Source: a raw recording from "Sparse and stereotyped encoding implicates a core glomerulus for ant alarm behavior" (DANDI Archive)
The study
The authors image calcium in the antennal lobe, the brain's first smell centre, of living clonal raider ants (Ooceraea biroi), and ask how alarm pheromones are represented across its glomeruli and how alike this is between individuals.

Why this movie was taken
It is one of many recordings in which ants received alarm pheromones, general odorants or paraffin oil (negative control); it was not chosen for what it shows. Here a worker 98-104 days into adulthood received the alarm pheromone 6-methyl-5-hepten-2-one (12%) from 2.3 to 7.3 s. Olfactory sensory neurons express GCaMP6s (ObirOrco-QF2, 15xQUAS-GCaMP6s), brighter when calcium rises. Right antennal lobe; up is lateral, right is anterior, though the picture may be rotated or mirrored. Left panel: fluorescence, dim planes brightened. Right panel: rise over the first two volumes, black 0% or less to white +150%; falls are not shown. Two-photon, 40 volumes at 0.83 per second, 0 to 47.18 s; 0.385 µm per pixel. Maximum projection of 8 of 33 planes, 15 µm apart, 35-140 µm deep, so depth is lost. Sideways shifts were cancelled, but depth drift and bleaching were not; movement can cause speckle, patches or bright edges at right.

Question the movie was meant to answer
Does fluorescence in the antennal lobe change around the odour period, and if so where, when and for how long?

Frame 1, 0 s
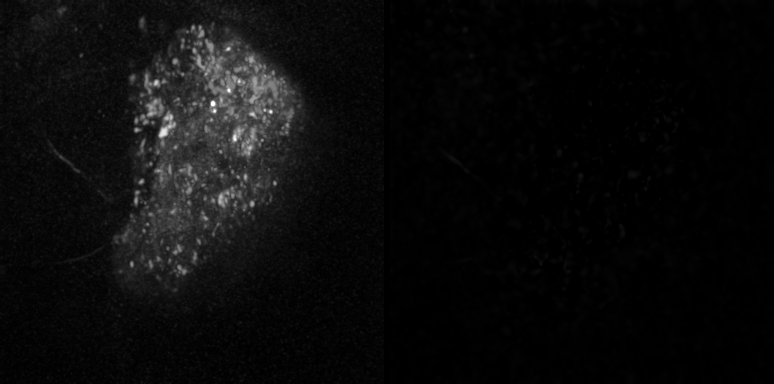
The tissue is the right antennal lobe, where olfactory sensory neurons from the antenna end in glomeruli, the small synaptic knots in which they pass odour information to projection neurons and local interneurons. In insects generally, neurons carrying the same odorant receptor converge on the same glomerulus, and clonal raider ants have about 500 of them. Each receptor works together with the co-receptor Orco as an odour-gated cation channel. Binding depolarises the neuron, and spikes reaching its axon terminals open calcium channels that drive transmitter release. GCaMP6s, expressed through Orco, reports that calcium in the sensory axons only, so the downstream neurons stay dark. The experiment asks which glomeruli 6-methyl-5-hepten-2-one will recruit, and for how long.

At 0 s the pheromone is still 2.3 s away, and the sensory axons are at rest. Their resting GCaMP signal fills the lobe as a mottled neuropil studded with bright puncta, probably dense or strongly expressing terminals; brightness here reflects expression and overlapping depths as well as calcium. Two thin fibres beside the lobe could be stray axons or autofluorescent tracheae. The change map is almost empty, as it must be when this volume helps set the baseline, and its faint flecks look like noise or slight movement rather than a glomerular response.

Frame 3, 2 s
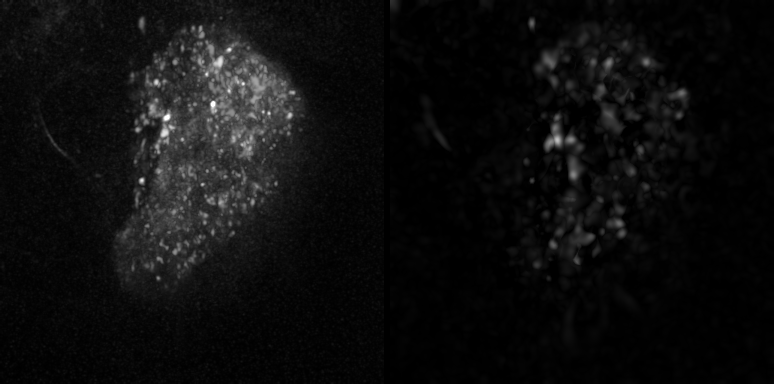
The brain is probably shifting in depth as the recording starts, so a sensory response cannot yet be separated from movement. From frame number this volume falls near 2.4 s, just after 6-methyl-5-hepten-2-one begins, and the change map goes from almost empty to scattered patches across the lobe, strongest along the dark cleft near one edge, with a smooth, elongated patch in the interior. Part of that suddenness comes from the first two volumes serving as the baseline. Calcium entering terminals whose receptors bind the pheromone could contribute, since GCaMP6s can begin to brighten within tenths of a second.

However, the fibre outside the lobe already changes course between 0 and 1.2 s, before the odour, and goes on to brighten in the map, while the second fibre disappears and many puncta are rearranged. Calcium cannot redraw a fibre's path; sampling it at a new depth can. Muscles, haemolymph pumping or settling of the preparation may be displacing the brain, and a start before the odour argues against a reaction to it. A true glomerular response should appear as a compact patch that persists over the coming volumes.

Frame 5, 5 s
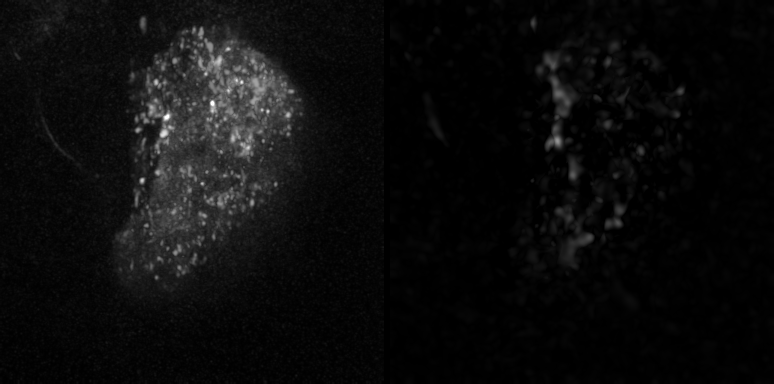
The sensory axons now offer one candidate odour response, while much of the earlier signal fades as movement would. With 6-methyl-5-hepten-2-one still flowing, the two patches along the cleft last through all three volumes, but they peak near 3.6 s and dim by 4.8 s. The elongated interior patch seen at 2.4 and 3.6 s loses about two thirds of its rise in the same step. The fibre outside the lobe, which carries no odour response, rises and falls with them. The brain has therefore probably moved partway back toward its starting depth, taking the interior patch and many of the scattered patches with it.

Against that trend, a broader patch appears by 4.8 s farther up the same edge. Terminals of one or a few neighbouring glomeruli could be admitting calcium there, with a delay of a second or two for odour to reach the antenna and GCaMP6s to brighten. However, this edge, where bright tissue meets dark, is also where a small shift most easily mimics a rise. Most of the lobe shows no sustained rise.

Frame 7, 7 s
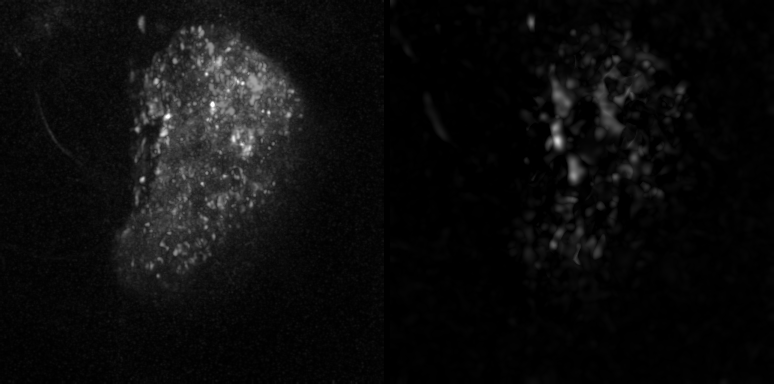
The sensory axons still show no response to the pheromone that stands clear of movement. While 6-methyl-5-hepten-2-one is flowing, the smooth, elongated interior patch that was present at 2.4 and 3.6 s returns at 6.0 s in the same place and is stronger at 7.2 s. Terminals of one or a few glomeruli could be admitting calcium there. But a patch that was present as the odour began, went with the cleft patches at 4.8 s and now strengthens beside them behaves more like tissue moving in and out of the sampled planes.

The broader patch beside the cleft is steadier. It keeps almost the same strength from 4.8 to 7.2 s, while the two cleft patches weaken at 6.0 s and then surge together with the small body beyond the lobe's tip. That steadiness makes it the better candidate for calcium so far, although it borders dark tissue, where a tilt can imitate a rise. A patch near the lobe's far end is gone by 6.0 s. The odour is only now about to stop, so how the signals decay is still unknown.

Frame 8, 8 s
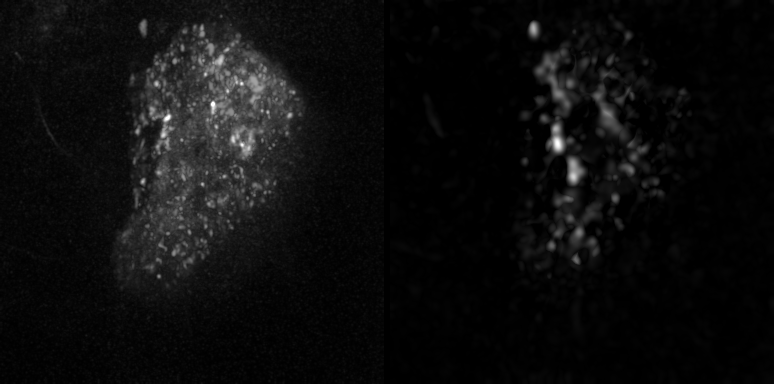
The brain is probably moving again, because sensory axons and landmarks brighten together about 1.2 s after odour delivery ended. The two cleft patches rise by half, the interior patch reaches its strongest level so far, and the small body beyond the lobe's tip more than doubles, although that body lies outside the neuropil. The outside fibre dims at the same time, which fits a tilt that affects landmarks differently. Calcium outlasting the odour, through lingering 6-methyl-5-hepten-2-one, continued firing or slow GCaMP6s decay, could still contribute, but nothing here needs it.

The broader patch beside the cleft is the exception. A new extension runs from it toward that outside body and probably comes from the movement, but its original core keeps the strength it has had since 4.8 s. A few neighbouring glomeruli holding raised calcium would behave this way, though its place along the cleft keeps an offset in depth possible.

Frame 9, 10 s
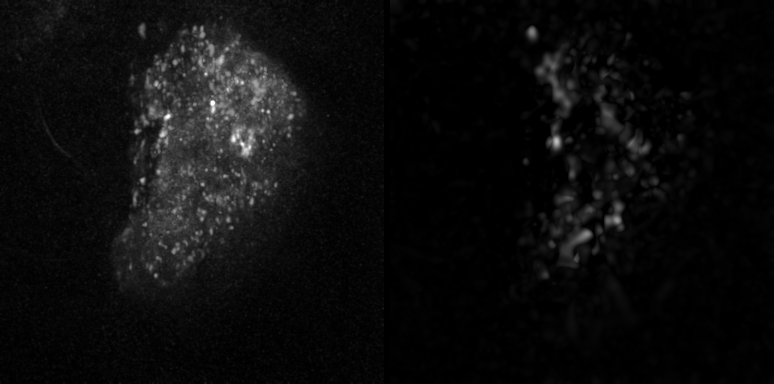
The sensory axons of a rounded, glomerulus-sized knot beside the interior patch now begin to brighten clearly, about 2.4 s after 6-methyl-5-hepten-2-one ended. The knot, visible as a cluster of terminals at rest, gains about a tenth in fluorescence in one volume while the surrounding lobe does not brighten, and a few spots appear in the change map at its site. Its terminals may be starting to admit calcium, perhaps after fainter gains from about 6 s, though one volume is a short test.

The interior patch dims by about a third, in step with the two cleft patches and the body beyond the lobe tip, so movement explains its fall at least as well as calcium clearance. One cleft patch loses most of its signal, while the other shrinks to a compact core. The broader patch beside the cleft dims only slightly, so it remains a weak candidate.

New irregular patches brighten near the lobe's far end. Their sudden appearance amid rearranged puncta suggests a new depth or tilt more than odour-evoked firing.

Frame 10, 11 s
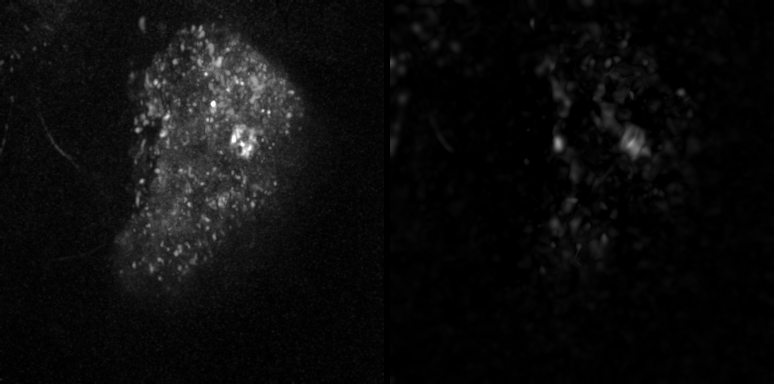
The sensory axons of one glomerulus are probably admitting calcium now, about 3.5 s after 6-methyl-5-hepten-2-one ended. The knot that began to brighten at 9.7 s fills out into a compact, rounded block in both panels. Terminals of one glomerulus firing together would brighten as a unit like this. The brain has moved again, since new spots and a second fibre appear beyond the lobe. Yet the pattern of puncta in the rest of the lobe closely resembles that at 6.0 and 7.2 s, and the knot is nearly 30% brighter than it was then, so depth alone is an unlikely cause.

The delay does not rule out the odour: in very similar recordings, responses were typically absent in volumes 1 to 5 and measured in volumes 9 to 14, which here would span about 10 to 16 s (PMC11265976). Spontaneous firing remains possible.

The interior patch dims further in place. The far-end patches largely vanish within one volume, supporting movement as their cause. The patch beside the cleft loses about half its rise, as decaying calcium or movement would, while the compact cleft core persists.

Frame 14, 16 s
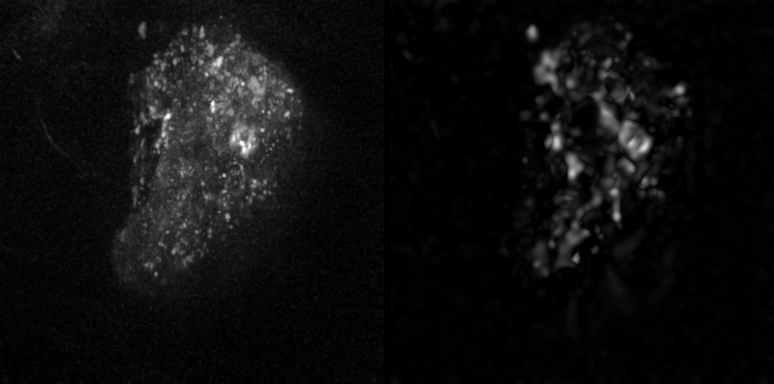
The sensory axons of the rounded knot stay bright for nearly 5 s, so its glomerulus probably holds raised calcium. The brain moved as the knot brightened, but through 14 s the rest of the lobe looks much as it did at 6 to 7 s, while the knot stays about 30% brighter than then. Lingering odour, firing that outlasts it, or a spontaneous burst could sustain this. In Drosophila, calcium in olfactory sensory axons can also stay raised after an odour ends (PMC5960692). At 16 s the knot shows a bright rim around a dimmer zone in the change map, probably because movement has shifted its terminals against their baseline positions.

The interior patch nearly vanishes by 13 s, then surges at 16 s, over 8 s after 6-methyl-5-hepten-2-one ended. The body beyond the lobe tip and patches across the lobe, including the cleft and far end, brighten in that same volume. Abrupt movement is the likeliest cause, and it can apparently recreate the interior patch, so that patch is a poor candidate for an odour response.

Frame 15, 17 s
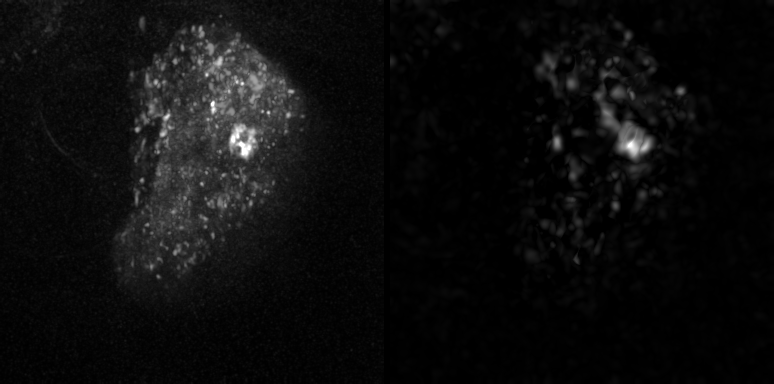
The sensory axons of the rounded knot brighten strongly while the rest of the lobe falls back, so one glomerulus is very probably admitting more calcium here. In one volume the dim zone inside its rim partly fills, and the knot stands out in the fluorescence panel as well, about a fifth brighter than at 16 s. Meanwhile the patches along the cleft, at the far end and beyond the tip fade together, which supports movement as the cause of their surge at 16 s.

Depth is a poor explanation for the knot. The pattern of puncta elsewhere in the lobe has returned close to that at 7.2 s, yet the knot is about 45% brighter than it was then. Small differences in depth may still alter its outline, and dark streaks in its rise probably mark terminals displaced from their baseline positions. At 9.6 s after 6-methyl-5-hepten-2-one ended, the knot is still gaining calcium, so its neurons are probably still firing, whether the odour started them or not. The interior patch dims but does not disappear.

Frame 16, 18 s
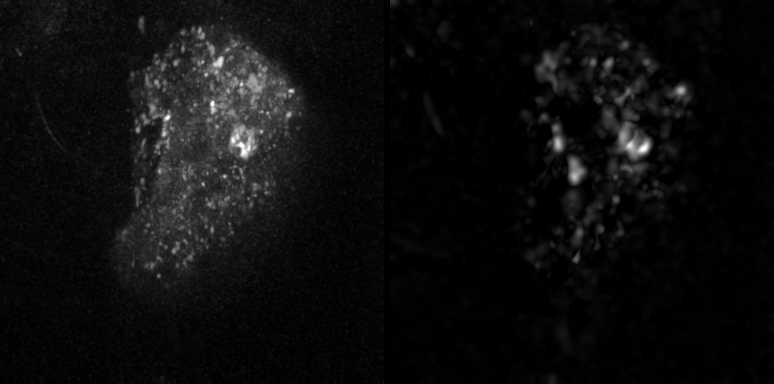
The brain has probably moved again, so most of this volume's changes cannot be read as calcium. The outside fibre changes course and returns to the change map as patches brighten at widely separated places: along the cleft, in the tissue just beyond it, and at the lobe's opposite edge. The patch beyond the cleft goes from a faint smear to a compact spot in one volume, as it did in the surge at 16 s. One glomerulus firing spontaneously could do that, but rising together with a landmark that carries no odour response makes movement likelier.

The rounded knot dims in its middle and keeps a strong rim on one side, in the same place. It loses about a tenth of its fluorescence but stays well above its level during the odour, so its terminals still hold raised calcium. The uneven, sudden loss in step with the landmarks fits displaced terminals better than calcium clearing, which would dim the whole knot.

The interior patch fades further and breaks up, nearly 11 s after 6-methyl-5-hepten-2-one ended.

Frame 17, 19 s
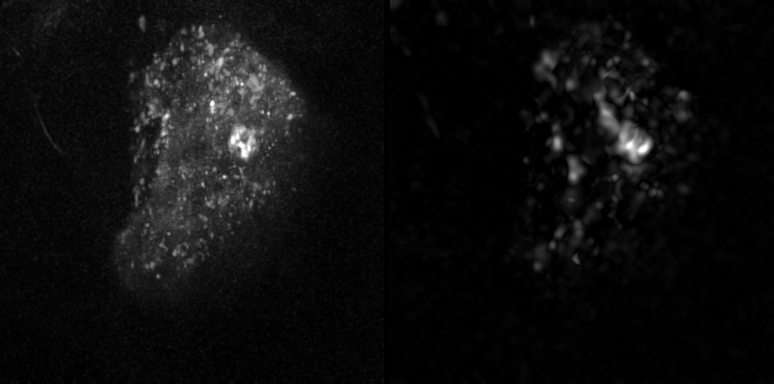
The sensory axons of the rounded knot again show strong calcium, as the knot regains its level of 17 s and fills along its lower side. It recovers while the cleft patches, the spot at the opposite edge and the outside fibre dim in the change map, the reverse of the last volume. Movement probably hid some of its terminals at 18 s and now exposes them again, so the recovery need not be a new burst. Its dark streaks stay in place while its signal grows, as displacement from the baseline would leave them.

The interior patch, nearly gone at 18 s, returns as a smooth, elongated area beside the knot. Joint firing of two neighbouring glomeruli could do this. But it takes the same form it had at 2.4 s and in the surge at 16 s, and fluorescence there gains only about 5%, so a changed depth or tilt is likelier.

With 6-methyl-5-hepten-2-one off for about 12 s, lingering odour, firing that outlasts it or spontaneous activity could keep the knot raised.

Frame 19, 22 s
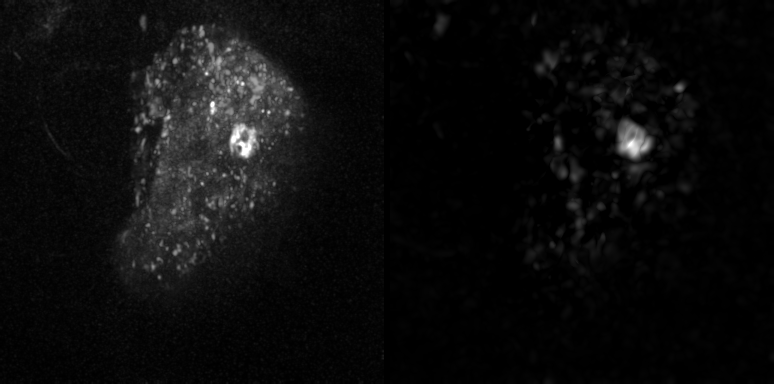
The sensory axons of the rounded knot still hold raised calcium, while the interior patch again behaves like a product of movement. Both are bright in the 19 and 21 s volumes, but at 22 s the patch loses most of its signal within one volume, as the outside fibre changes course and fades in the change map and the patches along the cleft and near the lobe tip dim. Calcium clearance could remove the patch this fast, but not redraw the fibre, so the patch's case as an odour responder weakens further.

The knot instead fills out into a broader, more even block and reaches its brightest level so far, so its rise survives a depth change that removes its neighbour. Sustained firing in one glomerulus would do this, about 14 s after 6-methyl-5-hepten-2-one ended. Its fluorescence is climbing gradually from volume to volume beneath the jolts of movement, which is how calcium would build up if its neurons keep firing.

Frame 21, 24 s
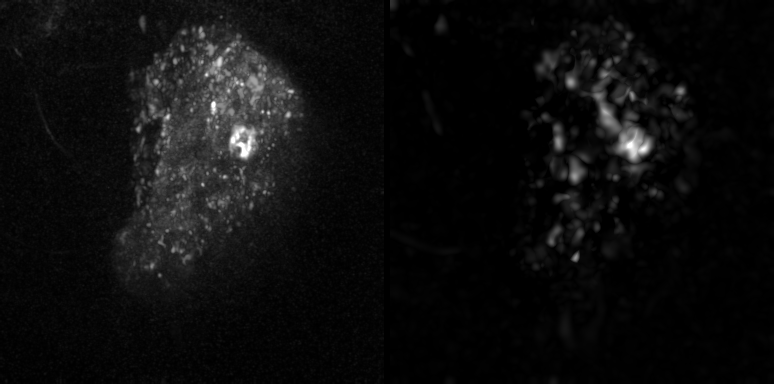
The brain has probably shifted again, changing which sensory axons the imaging planes sample rather than setting off a wave of firing across the lobe. Little changes at 23 s. By 24 s patches brighten along the cleft, toward both ends of the lobe and between them, as the outside fibre takes a new course and shows in the change map with faint second fibres. Those fibres carry no odour response, so their return argues against lobe-wide calcium entry about 17 s after 6-methyl-5-hepten-2-one ended.

The elongated interior patch comes back beside the knot in the same volume, after faint spots at 23 s. It disappeared and has now returned along with the landmarks, so its case as an odour responder weakens further, though a coincident burst is possible.

The rounded knot becomes uneven along its upper part but keeps its overall fluorescence, so its terminals probably still hold raised calcium, with the shift altering which of them are sampled.

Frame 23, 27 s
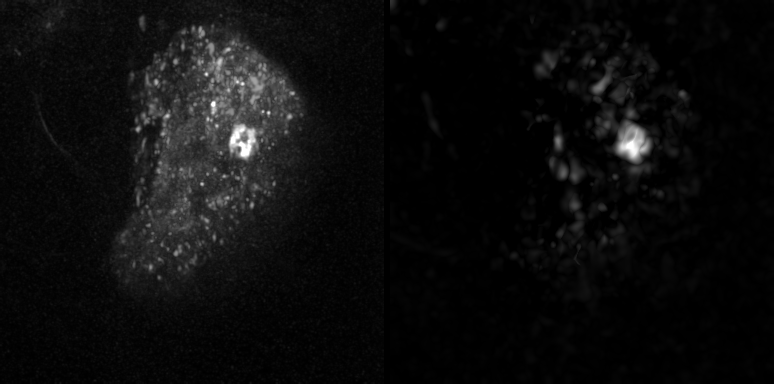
The sensory axons of the rounded knot keep their raised calcium, while the brain settles partway back and takes most of the other signal with it. By 25 s the elongated interior patch has broken into faint spots, and patches toward both ends of the lobe fade. By 27 s the knot instead fills out and regains its upper part, about 70% brighter than in early volumes that look most alike elsewhere in the lobe, as the outside fibre and the spots beyond the lobe dim. Firing in one glomerulus, now about 15 s long, would explain a rise that outlasts its neighbours.

Yet the knot also filled out at 17 and 22 s as the other patches receded, so depth probably sets how much of it is sampled, and the refilling need not be a new burst.

The interior patch fades at 25 s although the fibre brightens then, so the two are less tightly linked than I implied at 24 s; a tilt or a brief burst remains possible. About 19 s after 6-methyl-5-hepten-2-one ended, the odour may have started the knot's rise but need not be what sustains it.

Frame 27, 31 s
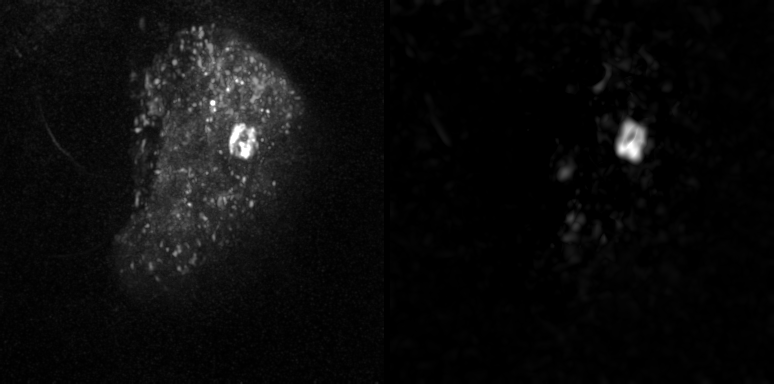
The sensory axons of the rounded knot again give strong evidence of sustained calcium, because their rise survives as the brain probably moves back toward its baseline depth. Around 29 s patches brighten along the cleft and toward both ends of the lobe, together with the outside fibre, and by 31 s nearly all have faded. The knot reaches its brightest fluorescence so far, about 75% above its resting level, and stays compact in both panels. It loses a side flank and a faint smear below it, so movement probably added those, while the core probably reflects terminals of one glomerulus firing for about 20 s.

The return is incomplete, since the fibre still follows an altered course, and the map hides falls, so an offset in depth could still change the size of the rise.

The elongated interior patch rises and falls with the fibre this time, which restores the link I loosened at 27 s and again favours movement. About 24 s after 6-methyl-5-hepten-2-one ended, the knot's activity far outlasts the odour. A stimulus can start such prolonged firing, but this volume cannot show that it did.

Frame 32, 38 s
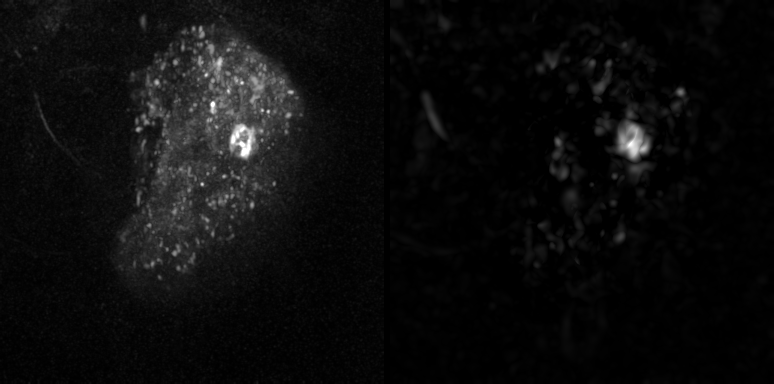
The sensory axons of the rounded knot probably still hold raised calcium about 30 s after 6-methyl-5-hepten-2-one ended, although their signal is weakening. The knot stays compact and bright through 34 s, then loses strength and becomes uneven by 38 s. Firing that tapers off in one glomerulus could cause this; calcium clearance after an abrupt stop would usually be faster. But the brain is also drifting, this time gradually. The outside fibre brightens in the change map from 33 s, and by 36 to 38 s faint spots spread through the lobe and beyond it. The knot's side flank and the smear below it return in step, which supports my reading of them as movement.

The partial return toward baseline at 31 s was therefore brief. The knot's fall may reflect a loss of sampled terminals as much as a loss of calcium.

A small patch between the knot and the cleft persists but breaks into a curved outline, which fits shifting terminals. No new response stands out from the drift.

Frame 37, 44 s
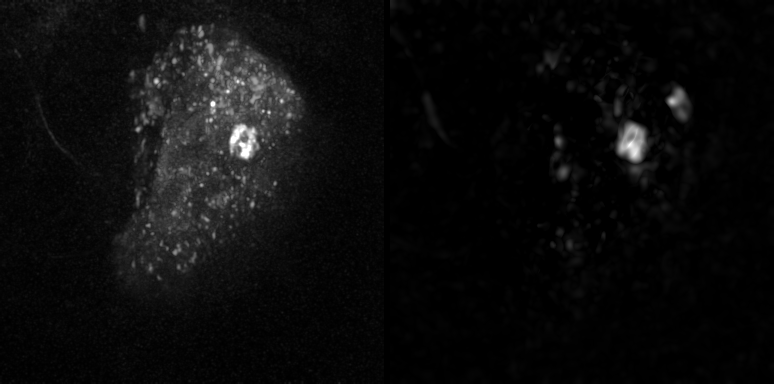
The sensory axons of a second glomerulus may be admitting calcium near the lobe's edge, on the side of the rounded knot away from the cleft. A faint, ragged patch there from 39 to 41 s becomes compact and clearly brighter at 42 s, then persists at 44 s. Patches at the lobe's far end surge at 39 and 41 s and have mostly faded by 42 s, and the outside fibre also dims, so the new rise runs against the movement. Still, it borders dark tissue, where a small tilt can mimic a response, and two volumes are a short test. About 36 s after 6-methyl-5-hepten-2-one ended, firing here would more likely be spontaneous than evoked.

The knot refills at 40 s, turns uneven with the movement at 41 s, then regains its compact block. This weakens my suggestion at 38 s that its firing was tapering off; changing depth probably altered which terminals were sampled, while their calcium may have stayed raised.

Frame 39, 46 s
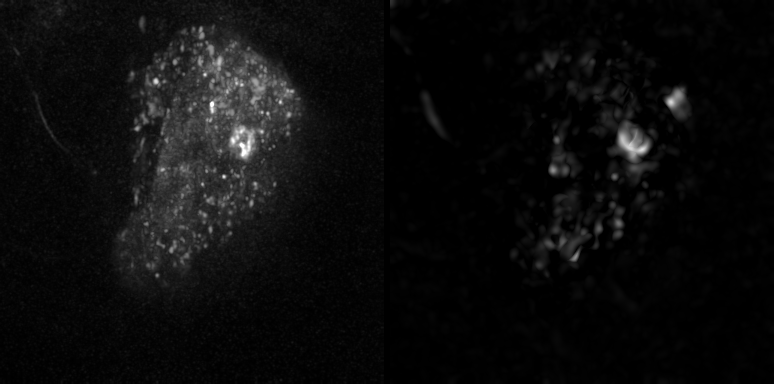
The sensory axons of the edge glomerulus probably still hold raised calcium, since their patch persists for a third and fourth volume, while the brain shifts again and disturbs most other signals. The patch is strongest at 45 s, when the outside fibre dims, then loses its lower part and some strength at 46 s as the fibre brightens. That supports activity modestly, although a tilt at this border could still produce the rise.

Scattered patches spread toward the lobe's far end at 45 s and strengthen by 46 s amid rearranged puncta, so a new depth or tilt is likelier than a wave of firing. The rounded knot dims and becomes a bowl with a darker centre in that same shift. Some calcium clearance could contribute, but it has refilled after similar changes before, so this need not mean its firing is ending. About 39 s after 6-methyl-5-hepten-2-one ended, the edge patch is too late to tie to the odour, whereas the knot's much earlier start leaves that open.

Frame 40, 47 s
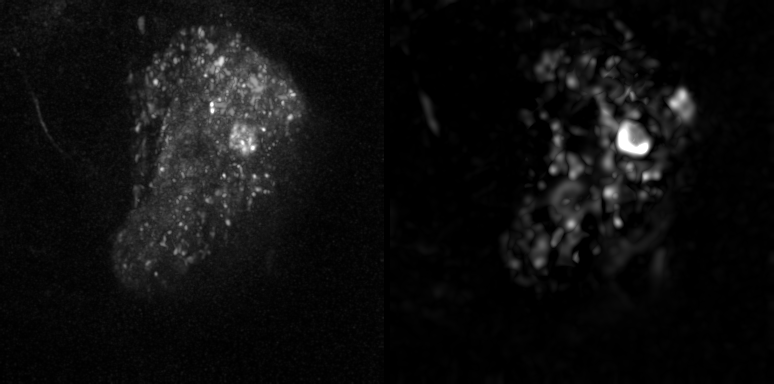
The brain probably shifts sharply again in this last volume, exposing another cross-section of the rounded knot's glomerulus while its terminals probably still hold raised calcium. The knot jumps to the strongest rise around it in the change map, with a bright rim on two sides and its dark streak nearly gone. Yet in fluorescence it becomes broader, more even and slightly dimmer, and patches appear throughout the lobe amid rearranged puncta, so the jump is not a fresh burst of firing. The outside fibre hardly follows, as with a tilt. The edge glomerulus keeps its patch for a fifth volume, modestly favouring activity there.

About 40 s after 6-methyl-5-hepten-2-one ended, the most persistent signal is still the knot's. It became clear at about 10 s, within the usual response window for such recordings, and outlasted every movement since, so it is the best candidate for an odour-evoked response. One trial cannot exclude spontaneous firing. The interior patch came and went with movement from 2.4 s onward, so it is not good evidence of a response.

